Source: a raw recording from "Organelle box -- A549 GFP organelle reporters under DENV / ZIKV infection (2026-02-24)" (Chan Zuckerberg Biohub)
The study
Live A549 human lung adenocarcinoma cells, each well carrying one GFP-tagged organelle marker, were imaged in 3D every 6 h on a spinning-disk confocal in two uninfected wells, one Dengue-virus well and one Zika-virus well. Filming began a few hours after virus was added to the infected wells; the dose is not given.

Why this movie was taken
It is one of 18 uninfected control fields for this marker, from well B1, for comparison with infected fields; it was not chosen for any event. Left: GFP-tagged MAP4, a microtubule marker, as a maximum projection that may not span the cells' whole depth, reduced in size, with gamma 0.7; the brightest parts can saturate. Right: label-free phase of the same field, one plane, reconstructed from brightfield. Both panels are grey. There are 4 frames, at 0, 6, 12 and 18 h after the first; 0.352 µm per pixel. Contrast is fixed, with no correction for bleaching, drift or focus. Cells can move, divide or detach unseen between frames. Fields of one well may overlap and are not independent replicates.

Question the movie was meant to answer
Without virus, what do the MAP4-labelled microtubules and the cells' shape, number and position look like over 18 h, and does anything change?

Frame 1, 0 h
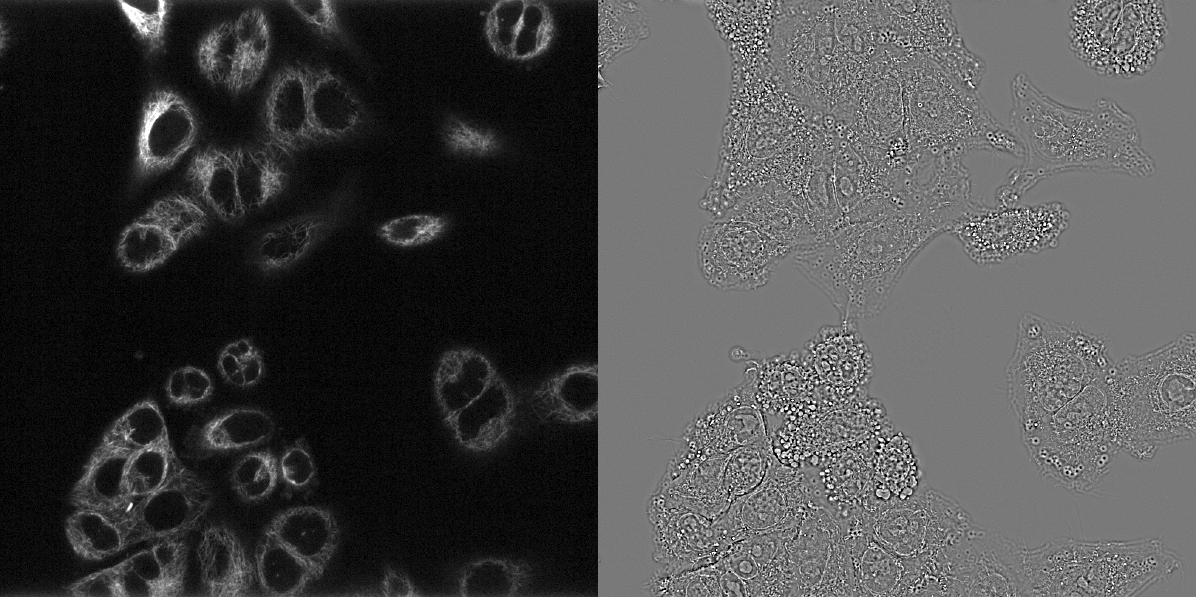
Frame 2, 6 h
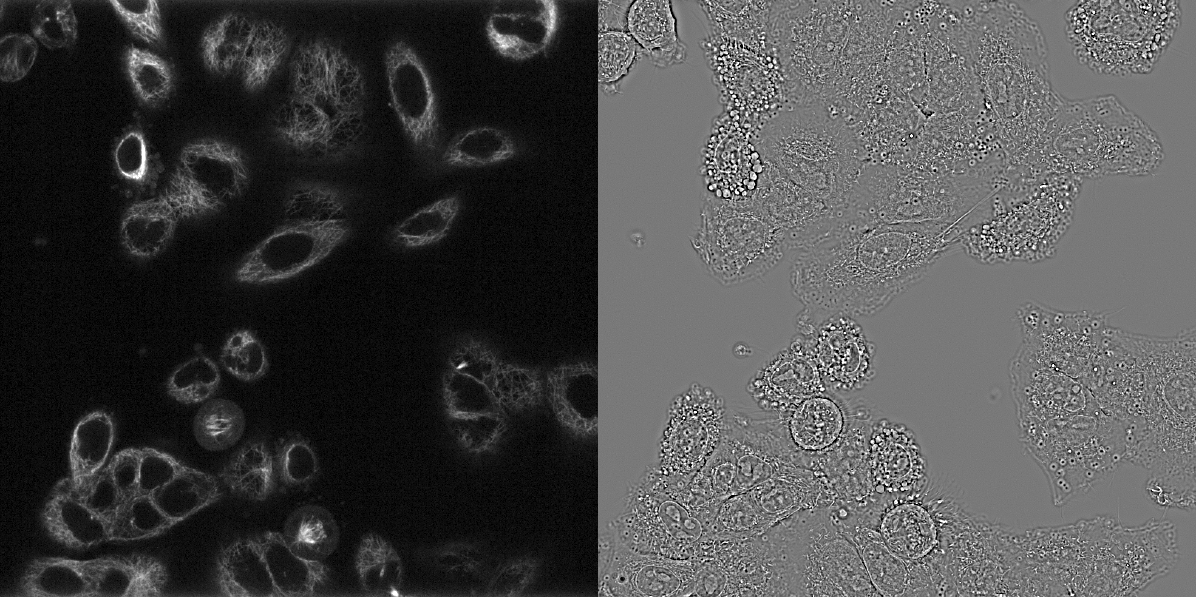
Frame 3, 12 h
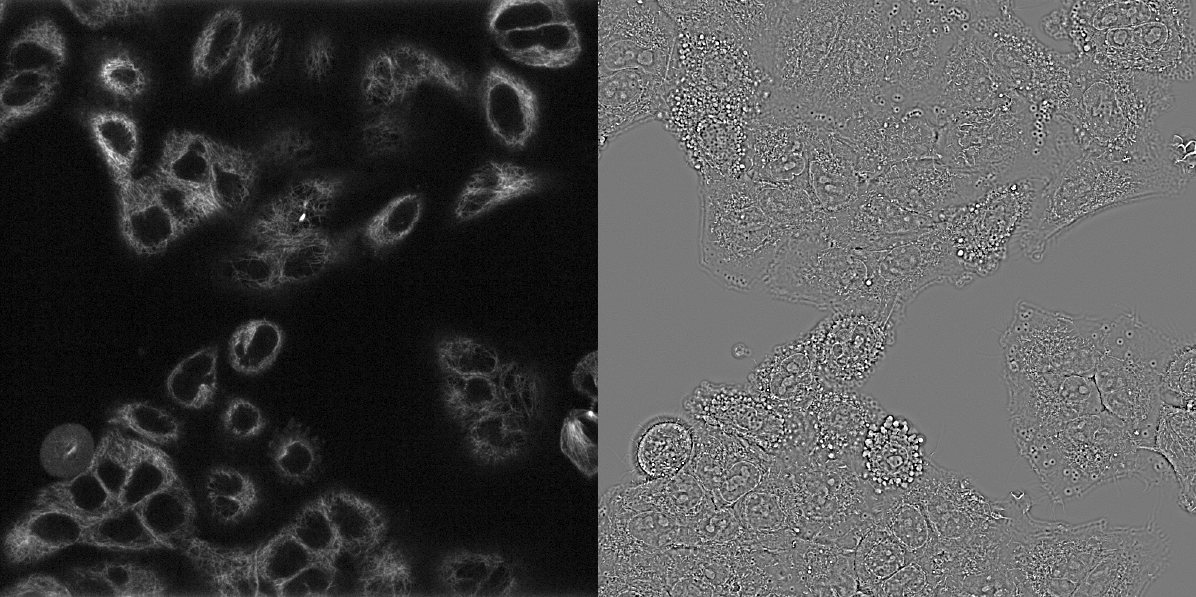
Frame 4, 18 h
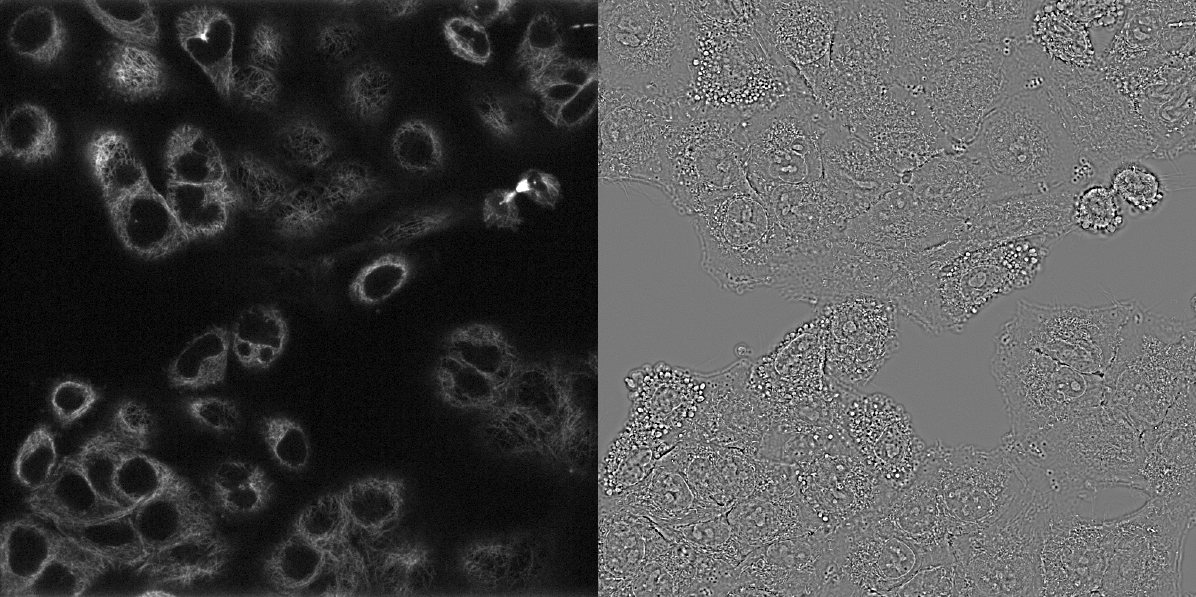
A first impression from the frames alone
The compartmented nuclear area changes its layout between frames, from several chambers to one cleft chamber and back to several. At 0 h MAP4-lined partitions split the dark interior of this small cell into several chambers. At 6 h there is a large chamber plus a small ring. At 12 h the best-matching cell has one oval chamber with a microtubule-rich wedge cutting into it. At 18 h a large chamber sits beside two small round ones. If this is one cell, it has not died in 18 h and its partitioning is rearranging, which fits a deeply lobed nucleus being folded or rotated inside its microtubule cage better than fixed, separate micronuclei. Microtubules and the centrosome can indent nuclei in other cells, but nothing here shows they cause these clefts. A multinucleate cell, large vacuoles, or replacement by a neighbour during a six-hour gap remain possible.

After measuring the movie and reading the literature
A divided nuclear area becomes mostly one chamber
In two neighbouring uninfected lung-cancer cells, a nuclear area split by microtubule-lined walls becomes mostly one chamber over 18 h, though one cell keeps small side chambers, and nothing here shows whether these connect or what causes the change.

Not tested, because the data do not allow it: whether the chambers connect, whether they contain DNA, and what moves the walls. What follows is a description of two adjacent cells in one field.

The flagged cell (A) is probably the same cell in all four frames. It moves about 2-6 µm per interval and stays beside the same neighbour, B. Its MAP4 signal is unsaturated, and the walls exceed pixel noise.

The first reader's sequence is roughly right but needs correction. Watershed finds four chambers at 0 h, four at 6 h, a large and a small one at 12 h, and a large one with two small round ones at 18 h; the largest holds 34, 56, 89 and 80% of the dark area. The exact counts depend on settings. The small 12 h chamber vanishes in 4 of 12 settings, and in 7 of 12 the large 18 h chamber is lost through its weak rim. The rise of the largest share from 0 to 12 h holds in all 12. B goes from three lobes to one main chamber by 6 h and at 18 h shows a bean-shaped chamber with a nucleus-like outline in phase.

The images therefore fit a lobed nucleus partly opening (about 50%), with separate nuclei or micronuclei at about 32%. The reader's preference for folding over fixed bodies is reasonable but undecided: a small chamber is present at every time in A.

Could the projection have made this? In part. The archive's projection may not span the whole cell, so a tilt or change of height can hide a wall or merge neighbouring chambers, and 6 h gaps hide intermediates. It is less likely to yield a doubling of dark area together with a similar change in B, but this is not excluded.

Both cells also grew in footprint (A 251 to 382, B 284 to 376 µm²), which suggested that spreading opens the nucleus. That test went against it: over 83 detections in six movies larger cells had slightly more chambers (rho 0.28, p 0.012), and in 14 linked pairs growth did not predict fewer chambers (rho 0.20, p 0.50). Most of the smallest detections (17 of 21) had one chamber. No movement towards a microtubule cause is justified either. The measured change repeats in 0 of 5 other movies; weaker changes are seen by eye in two.

No paper accompanies the data. Nearest is PMC13650492, which shows live that nuclear folds come and go in epithelial cells, reversibly on rounding and respreading, and are induced by loss of actin rather than of microtubules. PMC10308086 explains such folds by excess lamina area; drug studies link microtubules to lobing. What remains new is only an example in A549 cells under a microtubule label.

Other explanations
1. Separate nuclei or micronuclei plus a main nucleus, rearranged by rotation or by changing depth coverage: about 32%. For: at least one small chamber in every frame at the main setting, two clearly separate at 18 h. Against: four comparable chambers at 0 h become one dominant at 12 h in 12 of 12 settings, and B reaches one chamber. Not excluded, and compatible with the small bodies in the main explanation.
2. Nuclei growing or smoothing after an earlier division: about 8%. For: A's dark area doubles; A and B are adjacent and alike. Against: no mitosis or midbody seen for either.
3. Vacuoles or other MAP4-free inclusions: about 6%. At 0-12 h phase texture does not discriminate (chamber SD 44-69, cytoplasm 49-57). No large high-contrast vacuole is seen.
4. Replacement by another cell in a 6 h gap: about 4%. The A-B arrangement is kept and no competitor is seen.
Noise, saturation and duplicate frames: excluded as sole cause. Projection or focus: see full report; it could produce part of the change.

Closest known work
Nearest: PMC13650492 (opened in passages). Live MCF10A and RPE1: nuclear wrinkles form on cell rounding, are reversible on respreading as nuclear cross-section rises, and come and go in untreated sparse MCF10A; disrupting actin, not microtubules, induces them. Same: reversible nuclear folding in untreated or respreading epithelial cells. Differs: lamin label, frequent sampling; here two A549 cells, MAP4 only, deeper clefts. Left as new: only the example in A549 seen through MAP4.
PMC10308086 (opened in passages): excess lamina area folds in rounded cells and smooths on spreading; a model, with mostly fibroblast examples in the passages read. My population test did not find the size trend one might expect from it.
PMC12863304 (opened in passages): paclitaxel deforms interphase nuclei; multimicronuclei always arose after division. Drug-treated.
PMC516025 (opened in passages): nocodazole prevents and taxol induces lobulation in HL-60. Drug-treated.
PMC12910434 (abstract opening only, not opened): shear smooths wrinkled endothelial nuclei.

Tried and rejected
Spreading as the cause was my first conclusion; the cross-cell and linked-cell tests did not support it and it is withdrawn as a title and as a cause. Global-threshold chamber segmentation merged A with B at 6 and 18 h and lost open-rimmed chambers; replaced by watershed. Whole-panel phase registration gave implausible shifts. Phase texture as a nucleus-versus-vacuole test was inconclusive before 18 h. One by-eye sequence in folder other5 was dropped because the cell could not be followed.

